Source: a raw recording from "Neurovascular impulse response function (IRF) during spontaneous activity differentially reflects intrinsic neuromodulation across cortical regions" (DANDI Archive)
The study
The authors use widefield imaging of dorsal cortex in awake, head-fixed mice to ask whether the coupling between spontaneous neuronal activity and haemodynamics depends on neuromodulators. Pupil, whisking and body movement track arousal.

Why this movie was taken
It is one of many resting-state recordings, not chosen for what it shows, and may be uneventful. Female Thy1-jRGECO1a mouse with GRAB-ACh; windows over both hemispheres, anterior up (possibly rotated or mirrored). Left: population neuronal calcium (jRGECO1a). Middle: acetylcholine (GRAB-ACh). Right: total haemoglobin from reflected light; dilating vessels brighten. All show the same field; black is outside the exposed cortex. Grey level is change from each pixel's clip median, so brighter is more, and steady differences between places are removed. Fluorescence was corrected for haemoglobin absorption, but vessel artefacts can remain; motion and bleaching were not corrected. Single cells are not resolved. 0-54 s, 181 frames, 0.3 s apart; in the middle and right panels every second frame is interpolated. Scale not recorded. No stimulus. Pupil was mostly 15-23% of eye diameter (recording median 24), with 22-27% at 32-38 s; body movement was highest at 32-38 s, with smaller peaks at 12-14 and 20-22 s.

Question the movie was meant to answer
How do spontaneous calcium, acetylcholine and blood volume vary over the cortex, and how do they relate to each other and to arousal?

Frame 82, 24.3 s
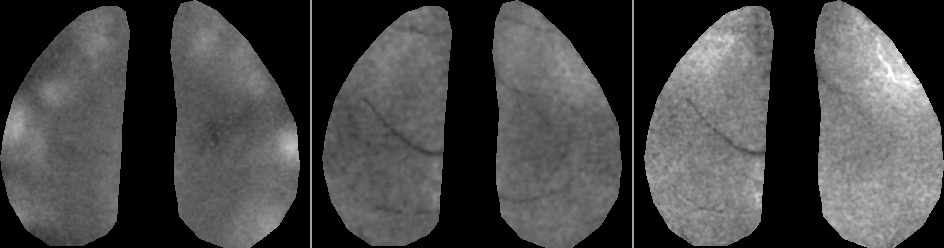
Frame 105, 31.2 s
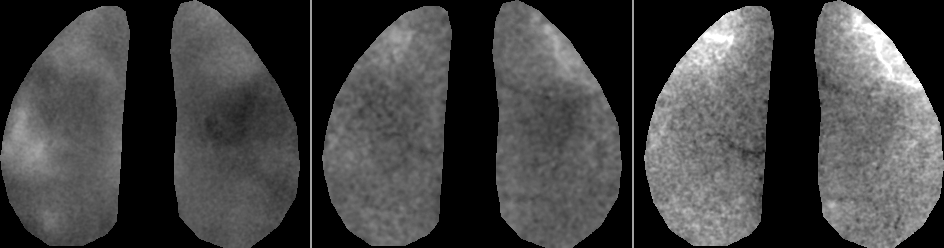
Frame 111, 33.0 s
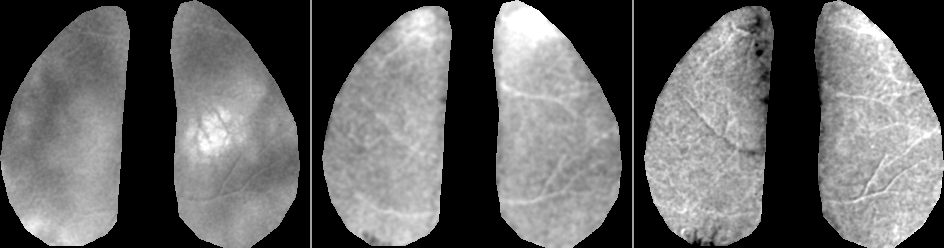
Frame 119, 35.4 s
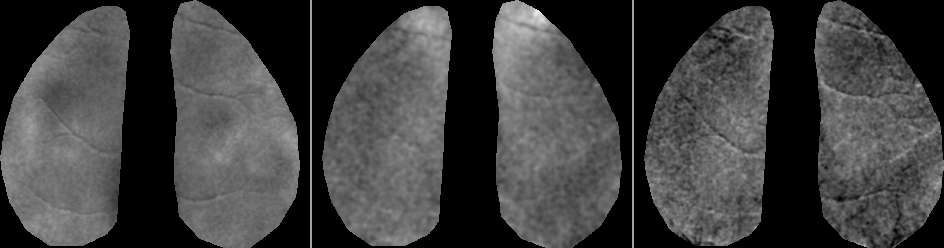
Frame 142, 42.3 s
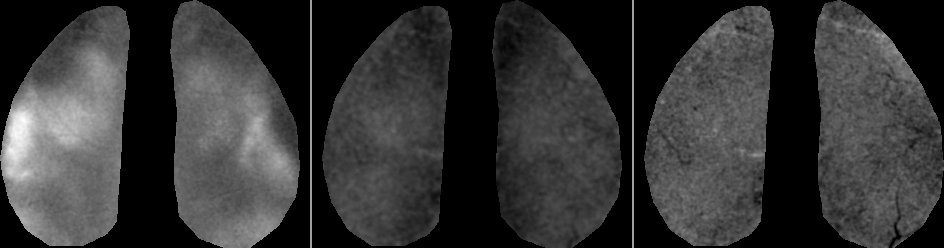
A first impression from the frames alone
Repeated strong central firing at high acetylcholine leaves almost no focal blood response. Seen: central calcium bursts at 32.1-33.0, 33.6-33.9 and 34.8 s while GRAB-ACh is raised everywhere. Blood volume at 33.0-33.9 s rises across the cortex with little focus over the firing patch. At low GRAB-ACh, the bursts ending at 7.8 and 48.0 s were followed by clear focal filling at 8.4-9.6 and 48.6-49.2 s. Inference: during arousal the local arteriolar response may be weakened or masked, by cholinergic or noradrenergic tone, by systemic dilation near its ceiling, or because these bursts were smaller than the one at 47.7 s. This bears directly on the study's question, but there is only one arousal episode.

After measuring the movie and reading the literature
Local blood response survives a high-acetylcholine arousal episode
When the mouse became aroused, blood volume rose across the whole cortex and hid the local increase over the firing patch, but in this one episode subtracting the shared rise reveals a local increase about as large as the one after a burst at lower acetylcholine.

Does arousal, with high acetylcholine, cut the local blood response to cortical firing? The first reader saw strong central bursts at 32-35 s with a diffuse blood rise, and contrasted them with focal filling after bursts at 7.8 and 48 s. Tests that could not be run come first: receptor block, norepinephrine in this mouse, and fully matched bursts. Cause is therefore untested.

The firing, the acetylcholine rise and the diffuse raw picture are real. Central calcium reached 7.3%, mean GRAB-ACh 4.0%, cortex-wide haemoglobin 1.7 uM. The missing focus is not, in the one episode there is. With the shared signal removed, haemoglobin over the patch rises 0.78 uM, against 0.68 after the 48 s burst. Its map resembles the calcium map (r 0.85), better than 43 of 43 maps from other times; its time course beats all but 3 of 141 shifted traces. The focus outlasts a collapse of the shared signal at 34.2-34.8 s. This is the refutation the finding named.

The contrast was also mislabelled: acetylcholine was 3.7% at 9.0 s, during the clear filling, which lay mainly over the other hemisphere.

A calcium-to-blood kernel trained outside the episode predicted the local trace (r 0.85; rise 0.84 observed, 0.74 predicted). On unsubtracted blood volume it failed in timing (r 0.01) though not in size. In three same-mouse movies 12 of 13 high-acetylcholine and 7 of 7 other bursts gave a positive focus. Across-patch gain fell at high acetylcholine in 0 of 4 other acetylcholine movies.

Several measurements lean the other way. Fitted gain in the episode is 0.206, against 0.237 outside and 0.295 around 48 s; the burst ratio is 0.19 against 0.24, and the median at high acetylcholine 0.15 against 0.24, without correlation (Spearman 0.08). Without anterior cortex the episode's rise is 0.47 uM against 0.70 at 48 s; a ring reverses that order. A 20-35% weakening, or sublinear summation, stays possible.

Processing matters. Mean subtraction inflates the focus because anterior blood volume was falling; 0.47-0.64 uM survives other references. Haemoglobin has one real sample per 0.6 s, the excerpt is 54 s, and movement may add to the shared signal: vessel-edge shifts are near their maximum.

The source abstract already reports kernel failure at high arousal; the paper was not found. The nearest opened paper, PMC4922613, separates local from pupil-linked global haemodynamics. Nothing new in kind remains: the inference is ordinary masking.

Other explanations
1. Focal dilation truly weakened or abolished by ACh or NE tone. Abolition is excluded in this episode. A weakening of 20-35% is not: ratio 0.19 vs 0.24 and median 0.15 vs 0.24 at high vs lower ACh, gain 0.206 vs 0.295. Against it: no correlation with ACh over 20 patch-events, ring reference reversed, no across-patch drop in 4 of 4 other ACh movies. About 10%.

2. Sublinear summation: 3 s of bursting gives a focus no larger than the shorter 48 s event (calcium sum 11.9 vs 4.1 %.s). Window gains are 0.06-0.14 in windows starting 33-36 s (mean reference), on the decaying plateau. A further burst at 37.2 s added only 0.23 uM (0.01 against the ring), at ACh near baseline, which fits this or adaptation rather than ACh. About 20% as a contributor.

3. Smaller bursts: peak calcium is similar (7.3 vs 8.0%) and the sum larger, so smaller firing is not the cause.

4. Systemic dilation near a ceiling: patch HbT reached 2.03 uM at 34.2 s against 1.88 at 49.2 s. Not needed, not excluded as a minor factor.

5. Motion or vessel-shift artefact in the global trace. Shift-like edges are at the 97-98th percentile at 32.4, 33.0 and 34.2 s, and global HbT falls 1.98 uM in one 0.6 s step, the clip's largest. It may distort the shared signal; it would not easily make a calcium-shaped focus. About 40% as a contributor to the global component.

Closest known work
Nearest: PMC4922613 (opened): haemodynamic activity in awake mouse visual cortex is the sum of a local component and a large global component that correlates with pupil. Same: a focal response under a shared signal, recovered by separating the two. Differs: visual stimulation, visual cortex only, no calcium or ACh. Left as new: nothing in kind; only that the case here has calcium and ACh recorded together.

PMC10352318 (opened): arousal transitions occlude sensory-evoked neurovascular coupling in neonatal mice, although coupling is intact. Differs: neonates, awakening, blood-volume decrease.

PMC7758068 (abstract only): sleep-state blood-volume changes exceed evoked ones.

Source record abstract: kernel failure at high NE and pupil.

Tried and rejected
Absence of focus: rejected by mean and ring subtraction and by spatial and temporal nulls. Anterior HbT decay as the sole cause: rejected, since without anterior cortex 0.47 uM remains and with the ring 0.64, but it does enlarge the 0.78. Smaller bursts: rejected. Display clipping: rejected. ACh-dependent loss of local gain: not found across patches or 20 patch-events; the lower median at high ACh (0.15 vs 0.24) is small-sample and unmatched. Higher gain at high ACh in other6 and other2 (shift p 0.01, 0.03; six movies tested) was not pursued. The 7.8 s event is poorly described by the right-patch kernel (observed/predicted 1.33-2.43; window r 0.23), so it is not a clean comparison. Not testable here: receptor block, NE in this mouse, full-rate unprocessed data, fully matched bursts.

